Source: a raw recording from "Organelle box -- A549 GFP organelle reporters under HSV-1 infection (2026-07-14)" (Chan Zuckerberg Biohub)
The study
Live human A549 lung adenocarcinoma cells, each well carrying one GFP-tagged organelle marker, are left uninfected or given mCherry-tagged herpes simplex virus 1 (HSV-1) at MOI 3 and imaged on a spinning-disk confocal every 3 h.

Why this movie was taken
It is one field of many in a collection pairing organelle reporters with label-free, nuclear and virus channels; nobody chose it for what it shows. This field is from virus-treated well D3; uninfected fields with the same marker come from wells A3 and B3. Top left: GFP, labelled ATG101 (autophagosome formation sites), but this name is doubtful: the pattern matches EDC4 (P-bodies) on other plates, so two lines may have been swapped. Top right: label-free phase, one plane. Bottom left: viral mCherry, which marks infected cells, one plane. Bottom right: Hoechst (DNA), one plane. Six frames, at 0, 3, 6, 9, 12 and 15 h after virus addition; 0.351 µm per pixel. GFP is a maximum projection that may not span the full cell depth. Fluorescence has gamma 0.7 and fixed contrast; the brightest parts can saturate. Bleaching, drift and focus are uncorrected. Cells can move, divide or detach unseen between frames.

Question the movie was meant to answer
Do the GFP reporter's pattern, cell shape, nuclei and viral mCherry signal change over time after virus addition, and if so how and in which cells?

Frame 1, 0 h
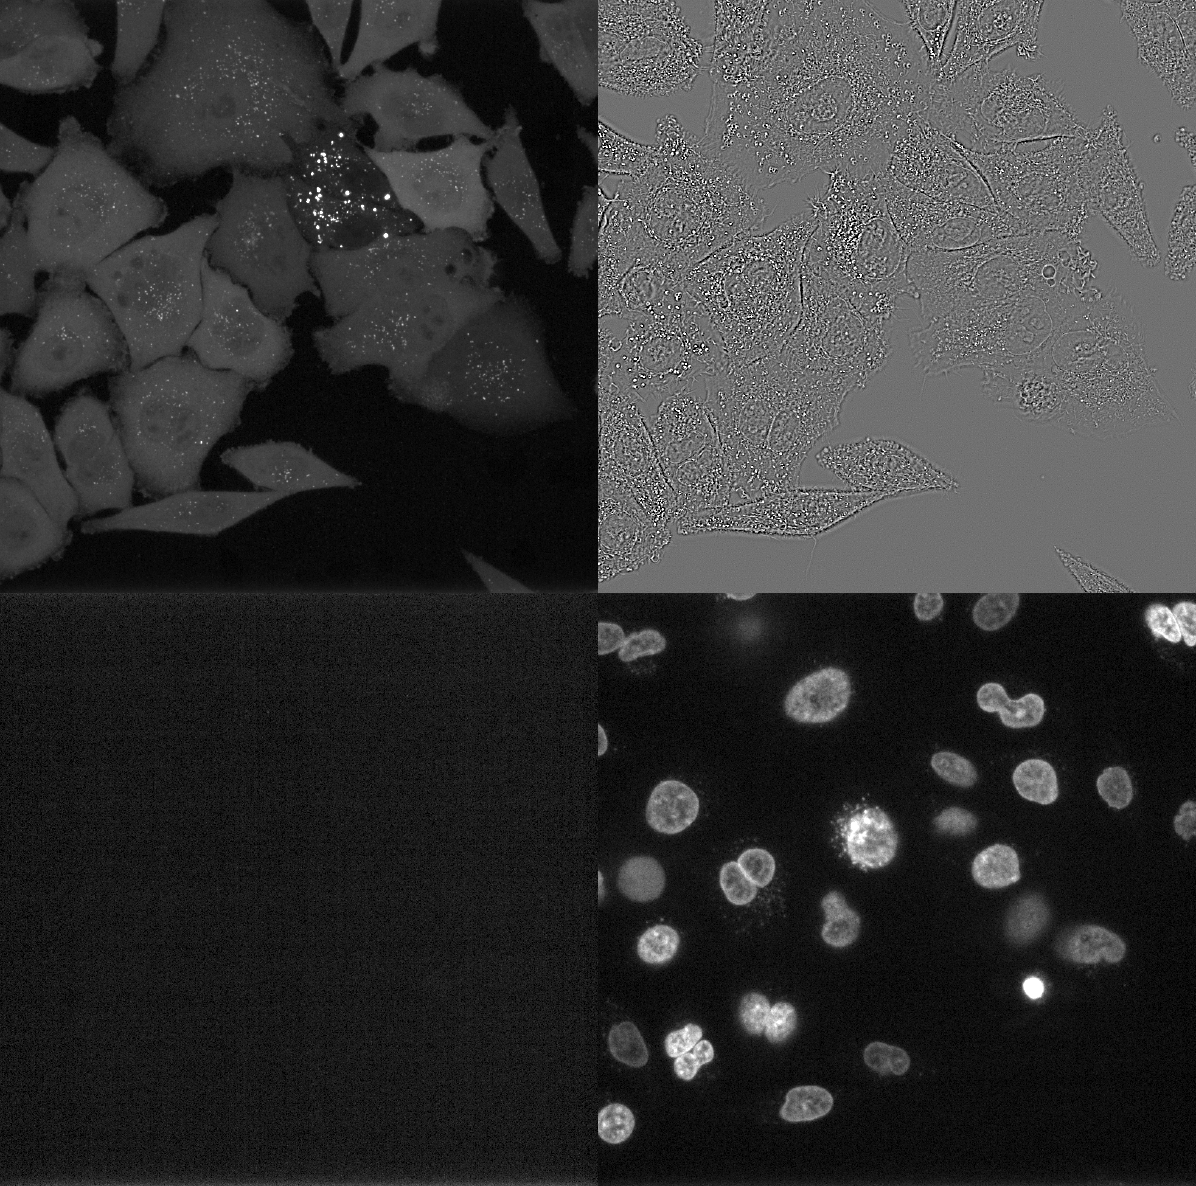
These A549 lung carcinoma cells are at the start of an HSV-1 challenge, still spread and attached in a patchy epithelial sheet, with no mCherry above background and so no detectable viral gene expression. That is expected at 0 h: from other work, HSV-1 must fuse with the cell, send its capsid along microtubules to a nuclear pore and release its DNA before viral genes are expressed. At a true MOI of 3, about 95% of cells should receive virus, though not in synchrony.

The reporter sits in a diffuse cytoplasmic pool plus small puncta. If it is EDC4, these are P-bodies, condensates of mRNA-decapping factors, which the viral RNase vhs might disturb by degrading mRNA; if ATG101, they are autophagy initiation sites, a pathway HSV-1 ICP34.5 restrains. The pattern alone cannot decide. One dim patch with two nuclei, so either two abutting cells or one binucleate cell, holds many large, bright foci: its reporter has mostly condensed. Uninfected wells contain similar foci-rich cells, so this is a trait of some cells in the line, perhaps from stress or high expression, and not a viral effect.

Most nuclei show textured interphase chromatin, and several are lobed or paired, so this irregularity predates infection. One compact, intensely Hoechst-bright body, granular in phase and resting where two broad cells meet, is probably a cell already dead. Elsewhere an attached, reporter-positive cell has a large, bright nucleus with Hoechst-positive specks beside it, so it is living but abnormal.

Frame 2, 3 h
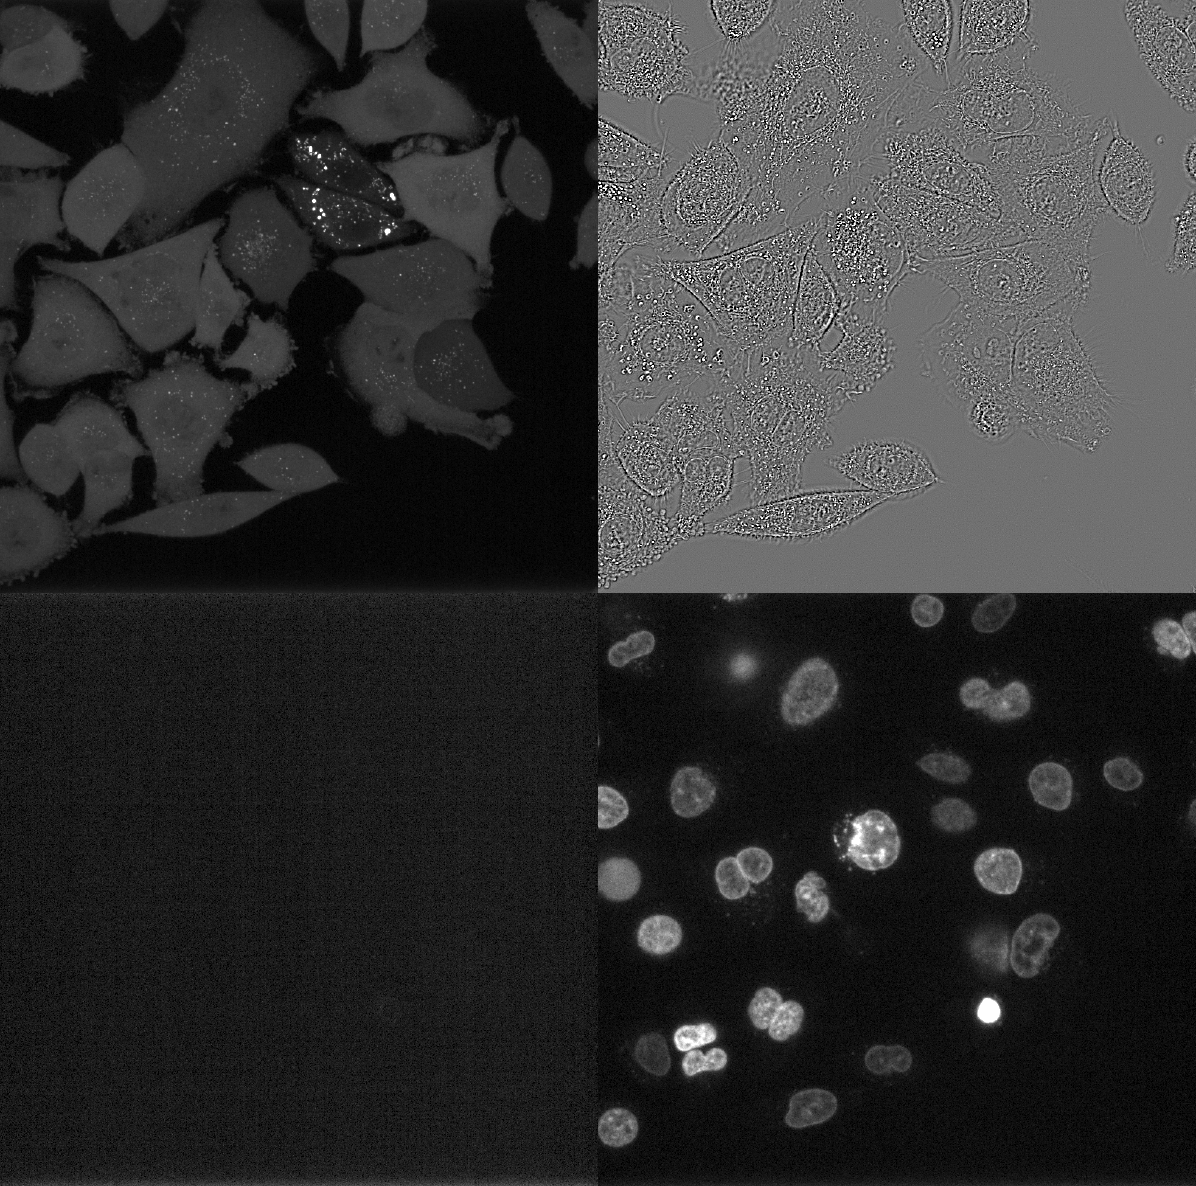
The cells begin to lose spread area before viral mCherry is detectable. The sheet shrinks from about 65% to 56% of the field, leaving smoother, narrower cells and wider gaps, whereas uninfected cells spread further over the same 3 h. Adhesion or cytoskeletal tension is therefore changing against this line's normal trend, perhaps in response to entering virus; another virus-treated well shows no loss yet, so local handling or migration remains possible. One cell draws out into a thin strip holding its nucleus, beside a nucleus-free lobe that is probably still part of it, and the nucleus crumples, probably as spreading tension falls. The absent mCherry means only that the tagged product has not accumulated and matured, not that entry failed.

Small reporter puncta become fewer only in step with the shrinking cell area, and their density falls more in uninfected wells. Nothing here therefore points to viral dissolution of P-bodies; bleaching, focus or recovery from handling could cause a decline shared by both.

The two foci-rich cells are now clearly separate, each with its own interphase nucleus, and both keep their foci. Sharing this rare state side by side, they may be sisters. The condensed dead body persists beside living cells, shifting with the edge of the cell beneath it.

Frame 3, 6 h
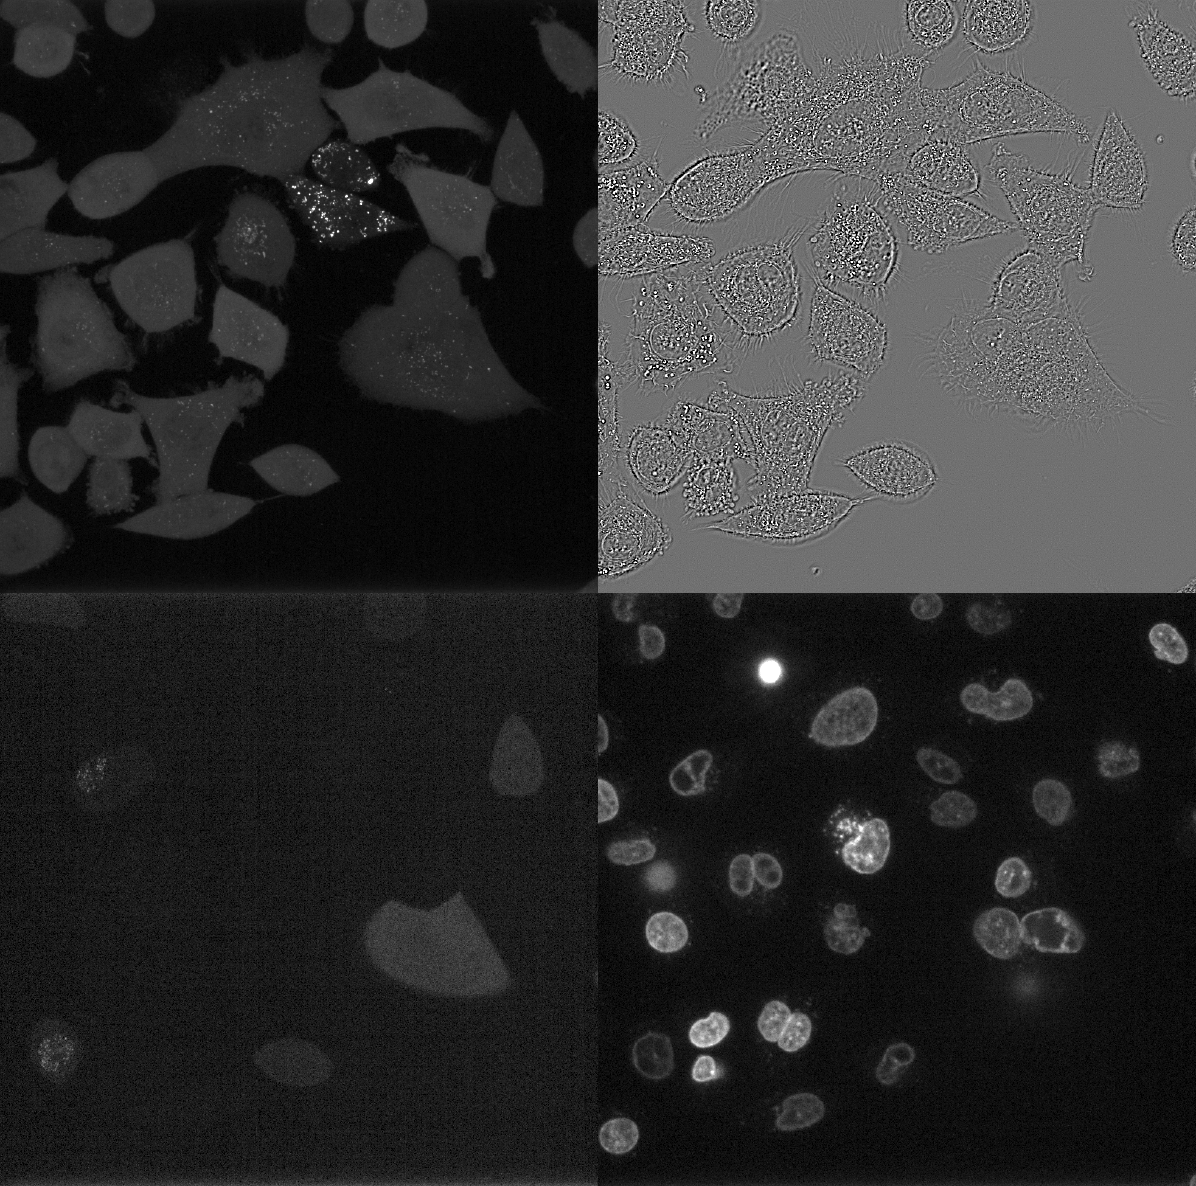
HSV-1 gene expression has now begun, unevenly: mCherry rises above background in about seven cells while most neighbours remain negative, so cells differ in infection timing or outcome. In two positive cells the viral product forms puncta within the nucleus, and in the others it is diffuse. The tagged protein is unnamed; the foci may mark replication compartments or capsid assembly sites, and in other work some tagged capsid proteins also aggregate in the nucleus [PMC3432071].

Infected nuclei are reorganising: chromatin moves to the rim and leaves Hoechst-poor interiors in both punctate cells, a small spindle-shaped cell and one nucleus of the large positive cell. Other work ties this to growing viral replication compartments, which displace chromatin as they merge [PMC6832731]. One small cell with diffuse mCherry keeps textured chromatin, so visible signal can come first; a paired nucleus in a negative cell clears only slightly.

The large positive cell is probably a fusion product. At 3 h a sharp step separated a brighter from a dimmer reporter cell; now one even reporter pool and one mCherry outline enclose two nuclei, though the event fell between frames.

Retraction accelerates, leaving about 42% of the field covered, and includes mCherry-negative cells, while uninfected cells keep spreading. The two foci-rich cells remain mCherry-negative, arguing against productive infection as the cause of their foci.

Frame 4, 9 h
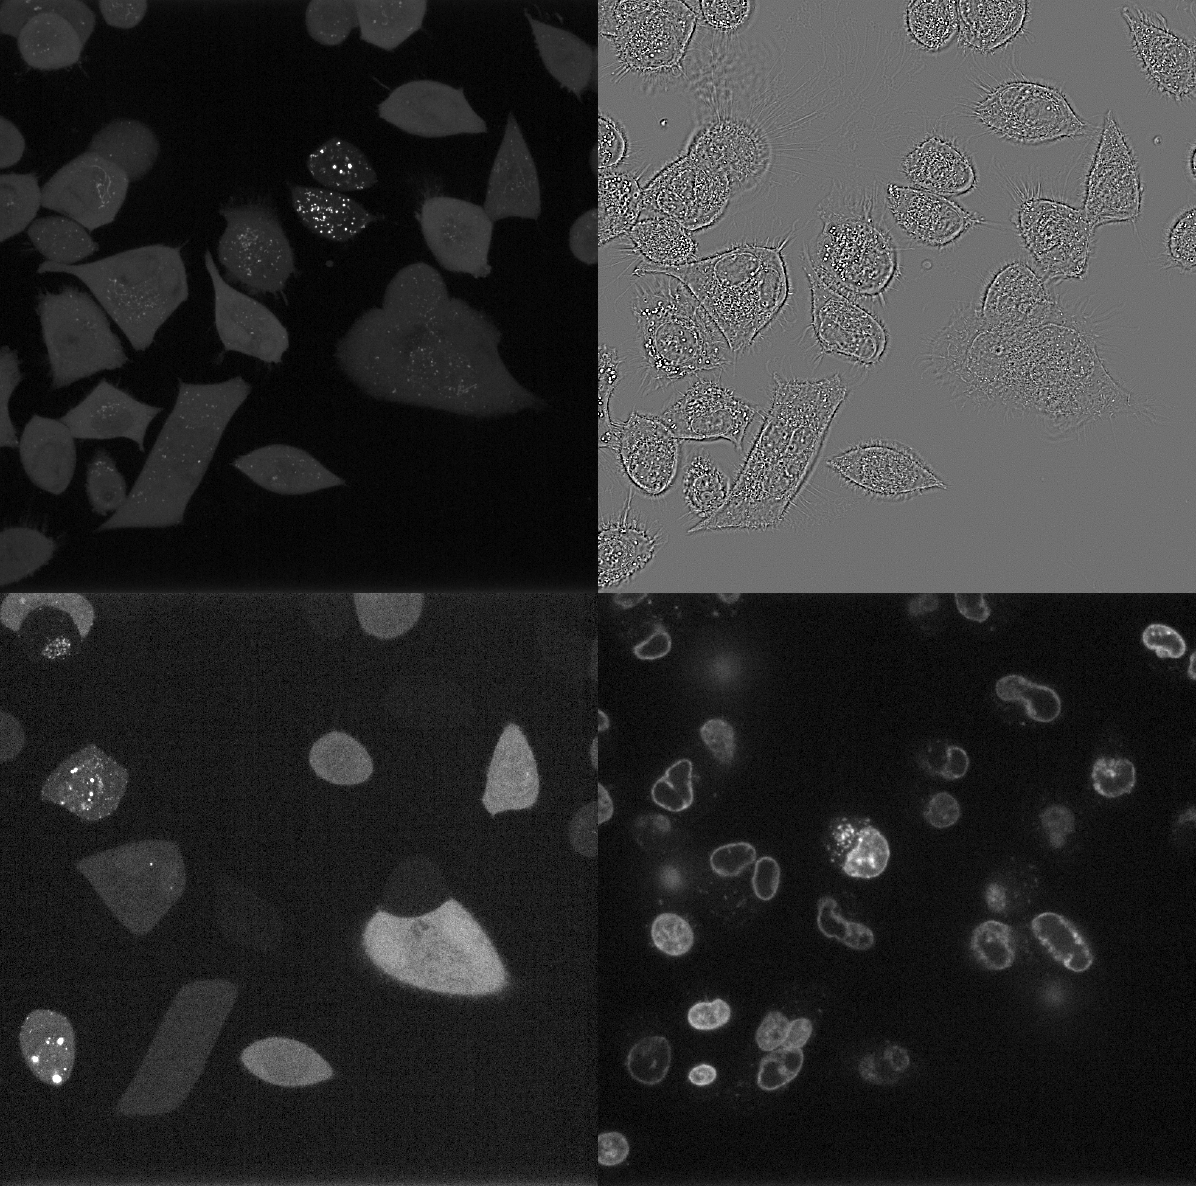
Viral gene expression is accelerating and reaching more cells: the 6 h positive cells accumulate much more mCherry and many neighbours become weakly positive. In the two punctate cells the foci in or beside the nucleus brighten, enlarging in one and multiplying in the other, over a new diffuse signal. A third cell now shows a cluster of fine nuclear foci, the stage the first two showed at 6 h, so this is a repeatable sequence of viral assembly.

Chromatin clearing spreads too. The polygonal cell with two nuclei has hollowed both as it turns positive, and a dumbbell-shaped nucleus is empty in a barely positive cell, so remodelling can precede strong mCherry. A bent nucleus is partly cleared.

The upper foci-rich cell is now infected and keeps its foci. In one punctate cell the reporter forms curved threads beside the indented nucleus, an arrangement unlike scattered P-bodies.

The broad upper cell has withdrawn, probably into a rounded body trailing retraction fibres, and coverage falls to about 32%. In fibroblasts, vhs lowers integrin-adhesion proteins by 8 h [PMC7925104], a plausible cause. Lower down, a two-nucleus cell and its spindle-shaped neighbour now appear as one body with three nuclei and even mCherry and reporter, suggesting fusion. Its paired nuclei still have textured chromatin, so here mCherry comes before clearing, perhaps shared through fusion. The large positive cell's sharp mCherry boundary with its dim neighbour argues against those two having fused.

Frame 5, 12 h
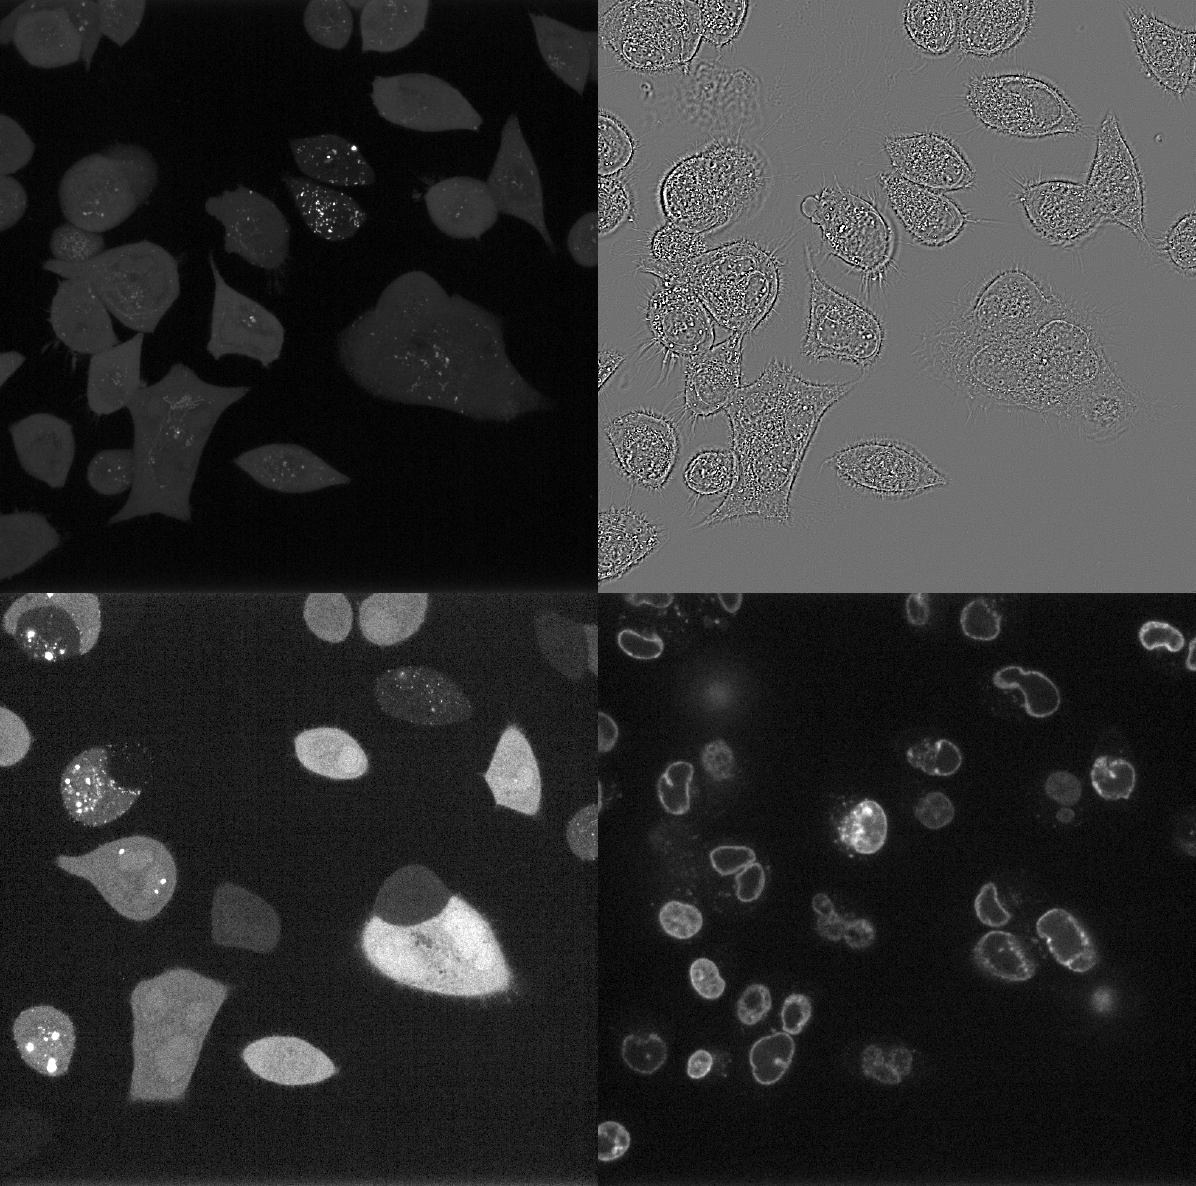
HSV-1 is still building up protein and reaching later cells. The earliest positive cells brighten, and the spindle-shaped cell with the dumbbell nucleus, hollow at 9 h while barely positive, now shows mCherry as fine puncta, so chromatin clearing preceded its viral assemblies. Several intact-chromatin neighbours remain negative, including the lower foci-rich cell.

Viral assemblies are brighter in the punctate cells. Beside one, tiny mCherry specks dot the outline of the rounded neighbour, which has almost no diffuse signal. They may be virions or capsids at its surface, fitting spread between cells, though overlap could explain it.

The three-nucleus body strengthens the fusion reading: its nuclei separate within one evenly filled cytoplasm and hollow further. As they do, nuclear mCherry becomes about 1.3 times the cytoplasmic level, having been equal at 9 h; the large cell shows a similar excess. Import into replication compartments could do this, but so could a small, freely diffusing protein filling space vacated by chromatin. The large cell's sharp boundary persists, although its dim neighbour's nucleus is now hollow too.

Reporter puncta cluster as short strings near nuclei in both multinucleate cells, and as a tight clump beside the bent nucleus, so this is not peculiar to fused cells. The attached cell with the large, Hoechst-bright nucleus and adjacent specks extends a bleb while remaining mCherry-negative, a sign of stress without detectable viral expression.

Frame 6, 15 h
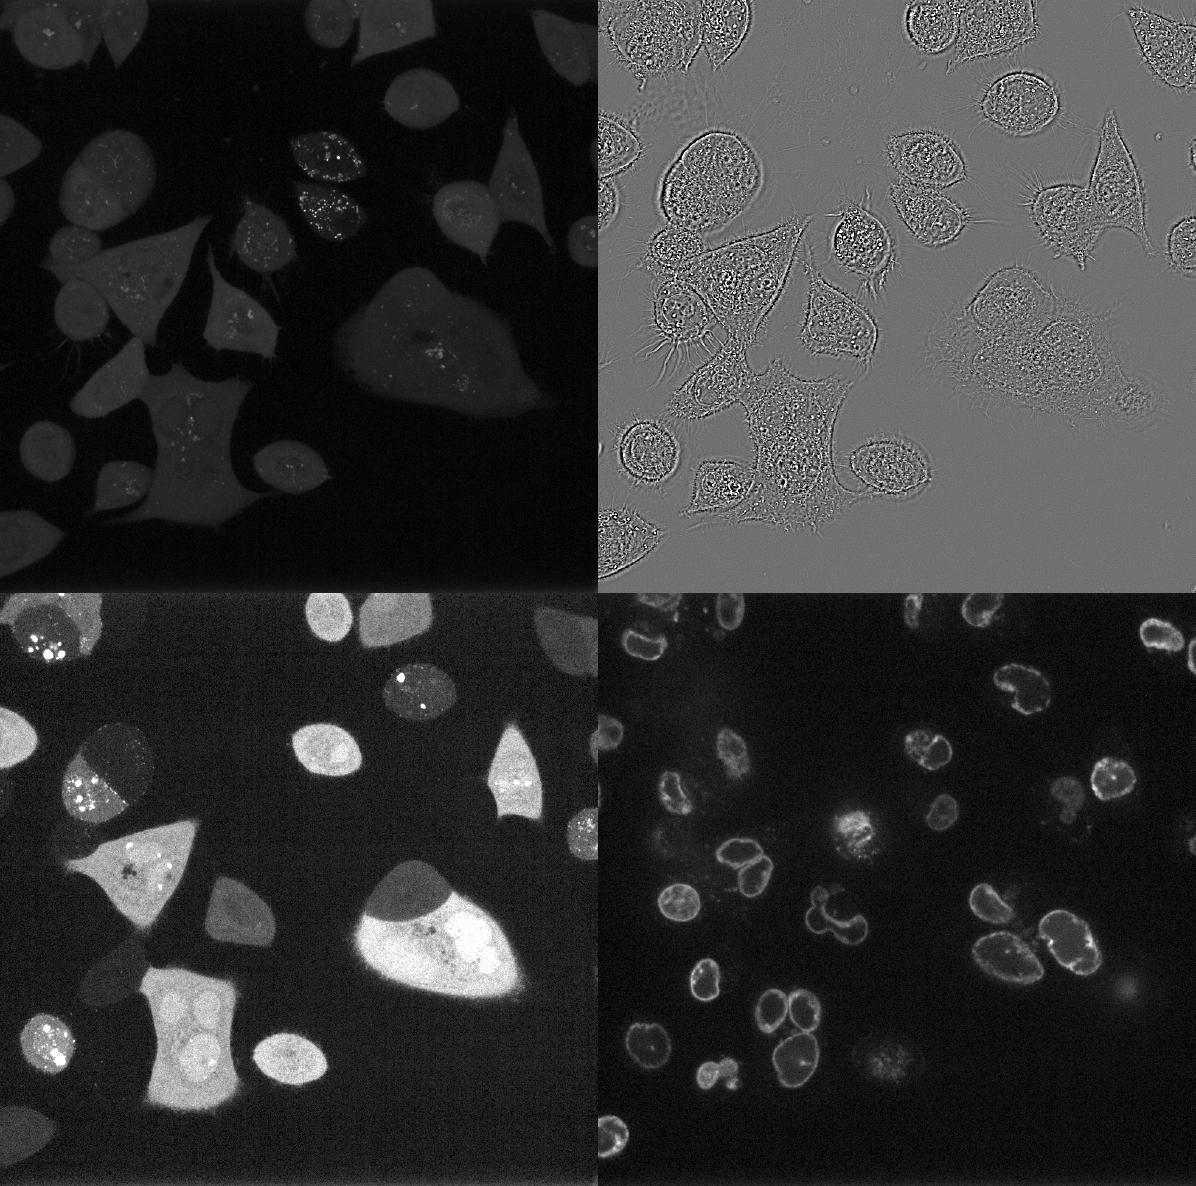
HSV-1 infection is still advancing, and few cells now escape it. Viral product roughly doubles in the three-nucleus body, whose nuclear excess stays near 1.3-fold. The late dumbbell-nucleus cell rounds up as its many fine specks give way to fewer, including two large foci, which supports coalescence or growth.

Infection also reaches laggards. The cell wedged between the polygonal two-nucleus cell and the three-nucleus body turns weakly positive just as its nucleus hollows, while the bent nucleus, in a cell already positive, is now clearly cleared along its whole length. Two cells touching the upper punctate cell gain weak diffuse mCherry, and specks line the outer edge of the larger one, whose chromatin is still textured. This strengthens probable spread, though late expression of the original inoculum would look the same. The lower foci-rich cell stays negative.

The mCherry-negative cell with the Hoechst-bright nucleus rounds and shrinks; its nucleus dims, loses its smooth rim and looks streaked. It is probably dying, though rounding also shifts the focal plane, and the specks beside its nucleus have been there since 0 h.

Reporter puncta gather tightly beside the large cell's nuclei. The reporter's typical cell brightness is now about 45% below its 0 h value, against 13% lower to 29% higher in uninfected wells, so bleaching alone cannot explain it. Host shutoff could, since fewer cellular mRNAs would replace the protein. Spread area has nearly stopped falling, at about 29% of the field.

